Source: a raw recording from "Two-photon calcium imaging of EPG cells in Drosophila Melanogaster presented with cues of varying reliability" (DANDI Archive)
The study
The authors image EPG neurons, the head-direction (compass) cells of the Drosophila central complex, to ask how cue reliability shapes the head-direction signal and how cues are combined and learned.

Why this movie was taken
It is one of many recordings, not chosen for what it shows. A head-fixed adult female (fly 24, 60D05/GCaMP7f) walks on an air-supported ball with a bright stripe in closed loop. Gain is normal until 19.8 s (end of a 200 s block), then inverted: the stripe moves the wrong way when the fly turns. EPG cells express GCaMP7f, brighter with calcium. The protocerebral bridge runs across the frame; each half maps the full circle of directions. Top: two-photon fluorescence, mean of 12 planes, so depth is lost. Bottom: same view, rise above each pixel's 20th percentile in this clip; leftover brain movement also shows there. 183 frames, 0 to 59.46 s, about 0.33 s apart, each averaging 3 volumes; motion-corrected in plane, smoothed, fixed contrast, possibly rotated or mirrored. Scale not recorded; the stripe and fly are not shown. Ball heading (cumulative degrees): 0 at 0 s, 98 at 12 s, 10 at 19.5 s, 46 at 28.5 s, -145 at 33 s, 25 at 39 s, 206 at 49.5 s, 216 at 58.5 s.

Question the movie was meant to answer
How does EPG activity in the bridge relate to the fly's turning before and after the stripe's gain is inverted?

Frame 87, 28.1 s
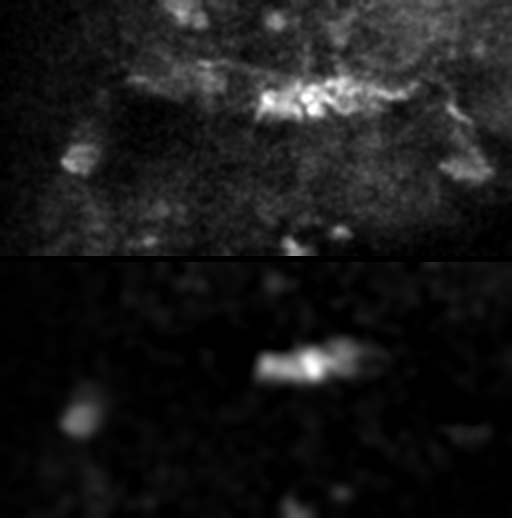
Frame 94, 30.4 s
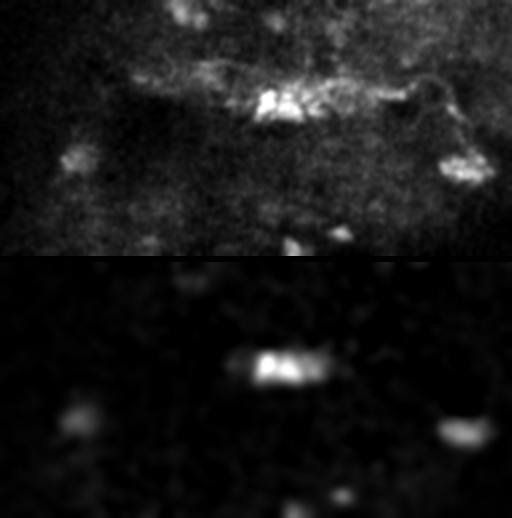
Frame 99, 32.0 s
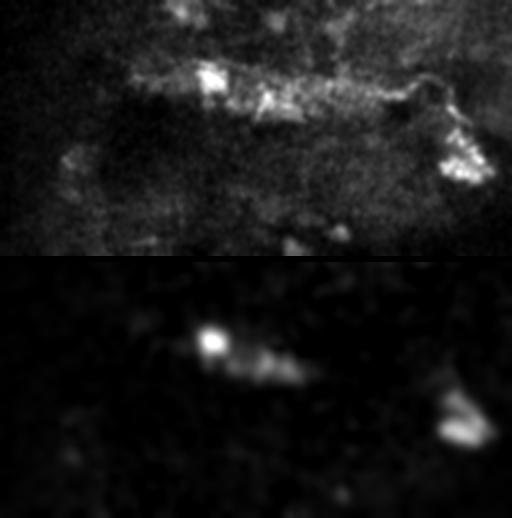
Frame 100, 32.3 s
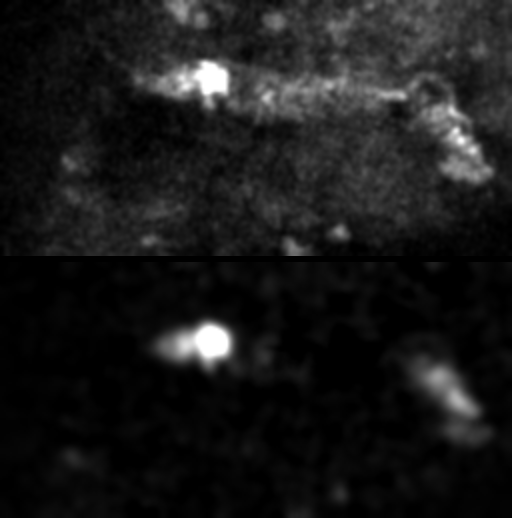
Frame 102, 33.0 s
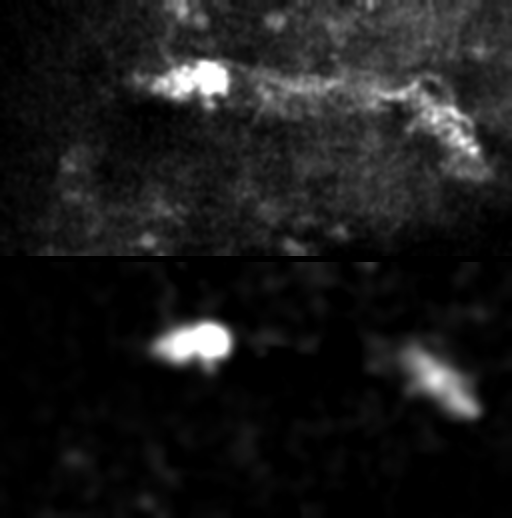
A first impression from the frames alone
Under inverted gain the bump behaves like a near-equal vector sum of two opposed cues: it holds, then flips when heading is about 90 degrees from its value at the gain switch. Frames and heading: the bump holds, weakens, then crosses between two main positions three times. Inference: if self-motion and stripe agreed at the switch (heading about 10), they then point to +D and -D. Their equal-weight sum stays at the start direction, shrinks as cos D, passes zero at 90 degrees and reappears on the opposite side. The predicted crossings are headings near -80 and +100. By linear interpolation of the 1.5 s values, heading is about -80 at the 32.0 s leap, about -77 to -51 at the 36.3-36.9 s departure, and about 96 to 131 at the 45.7-46.4 s departure. The midline cluster dims before the first and third crossings, and one bridge copy weakens before the second. The bump is broad or dim near the second and third crossings and strongest near 33 and 49 s, where the opposed cues come round to agree again. This replaces the summary's view of a cue winner that changes from stripe to self-motion: apparent stripe-following and self-motion-following may be one averaging process. Limits: this is a post hoc fit to three turns, the notes estimate about 150 degrees rather than 180, and the dim bump at 51-58 s is not predicted.

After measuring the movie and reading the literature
Compass follows reversed stripe in two of three turns
After the stripe was made to move the wrong way, one fly's compass signal moved in the stripe's direction in two of three turns and in the fly's own turning direction in the third, which an equal averaging of the two cues does not explain.

Two things come first. The tests that would settle this, stripe position and heading at volume rate over the whole inverted block, could not be run. And by plain error with the offset fixed at the switch, the first reader's equal sum beats stripe-following in this fly (26.6 against 35.2 degrees), winning 5 of 7 time windows.

The bump does occupy two main places and crosses between them three times. The equal sum says it should hold, weaken and flip when the fly has turned 90 degrees. In 2 of 3 turns it does not. In turn 1 it moves 73 degrees while the fly turns 76, before the predicted flip (slope -1.13). In turn 2 it glides back for about four seconds (slope -1.33) and is still far from its start when the fly is back at the switch heading, where the cues agree. Mid-turn profiles are not blends of the end profiles, while synthetic blends with real noise are recognised. The sum predicts a collapse of the bump in all three turns; it is seen in one.

In turn 3 the bump waits, broadens for about 1.3 s and goes to the far side in the self-motion direction. Stripe fails there (75-83 degrees). Self-motion and the equal sum fit equally well (about 38-54), so the cause is untested. Comparably weak bumps occur in normal gain (6 of the 8 weakest frames).

I therefore prefer stripe control in turns 1 and 2 and its loss in turn 3, at about 50%. Against it: the bump shifts less than the stripe predicts in the holds, no single lag suits both turns, and a stripe-heavy or time-varying sum remains possible (22%).

Among the other two flies that enter inverted gain, stripe has lower error than the equal sum in 2 of 2, but the margin in fly 17 almost vanishes with free offset and lag (35.6 against 37.3), its last 12 s fit no model, and fly 26 fits poorly. I make no claim beyond these flies.

Could processing produce it? The mean of 12 planes hides depth movement and 18 of 200 path positions are too dim. Fixed contrast clips some pixels (0.6% of one frame), which can distort strength. Averaging three volumes with 0.5 s decay would not collapse a moving bump in simulation (0.94 of median against 0.19). Heading every 1.5 s changes slopes, not their sign. The clip shows only 40 s of the 800 s block.

The source paper already reports stripe-following and unpredictable early dynamics. What is left is a description of three turns in one fly.

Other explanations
1. Stripe-heavy or time-varying sum, about 22%. For: 70% stripe has the lowest error of the fixed-weight models with free offset (19.1; stripe 20.4) and handles holds better than stripe (20 against 34, 29 against 39). Against: a fixed 70% weight fails turn 3 (67.6-80.7 deg) as stripe does; a weight that drifts below one half would resemble the preferred reading and was not fitted.

2. Equal-weight sum (first reader), about 8%. For: fixed-offset error lower than stripe in 5 of 7 windows; two-state error 30.3 deg, below all circular time shifts (median 97.5), but three turns between two positions make that a weak null; turn 3 is compatible. Against: gliding turns 1 and 2, wrong phase at D near 0, collapse in 1 of 3 turns, higher error in flies 17 and 26. A ring that restores bump strength could hide the predicted dip, but not the glide.

3. Self-motion plus fixed visual pull, about 7%. Best error 31.1 deg; only a simple version was tested.

4. Pure self-motion, under 2%: wrong direction in 2 of 3 turns; overall 34.0 deg.

5. Imaging or processing artefact for turn 3, about 6%: depth movement within the 12-plane mean or undecoded left-arm glomeruli. Against: in 13 sampled frames in-plane shift is at most 0.45 px, all normalisations agree. Bump speed alone does not blur it: a simulated moving bump with 0.5 s decay keeps 0.94 of median strength, observed 0.19.

6. Other, about 5%.

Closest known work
Nearest: PMC12321575 (opened), same data and protocol. Same: stripe-following under inverted gain and unpredictable early dynamics. Left as new: only a turn-by-turn description of one fly and the failure of the equal-sum reading; no new phenomenon is established.

PMC11365315 (opened, passages): ring-attractor simulation, weighted averaging at small conflict and winner-take-all at large; low, normal and high gain; no inverted gain in the passages read.

PMC3866453 (opened, passages): rodent head-direction model of cue averaging; at 180 deg static conflict the packet does not move; differs in species and in having no growing conflict.

PMC11349202, PMC9286743: seen in search only, not opened. PMC4704792 and PMC3866437: requested, not in the open collection.

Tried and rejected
Models over the inverted period with lags 0-2.3 s and three gains; per-window errors with simulated calcium decay, and strength simulations; blend test with synthetic positive control, and nine normalisations; heading shifts and separate halves; time-shift null.

Results against my reading: equal sum better with fixed offset in fly 24 and in 5 of 7 windows; no common lag for turns 1 and 2; fly 17 with free offset and lag nearly tied (35.6 against 37.3); in fly 17 the hand-set switch at 43 s also beat stripe (19.9 against 35.6), and its last window fits no model; fly 26 slopes are not near -1; in the inverted part of fly 20 the sum with a fitted reference (49.8) beats self (55.7) and stripe (73.1), though a constant bump does better (27.2). In fly 17 strength falls with |cos D| (-0.53), opposite to the sum.

Not used: right-half slope for turn 3 (unwrapping failure). Not fitted: time-varying weight.

Positive control: the decode follows heading in normal gain with errors of 14.3-19.4 deg in flies 19, 17 and 24, but 22.5-32.6 in flies 26, 20 and 29.

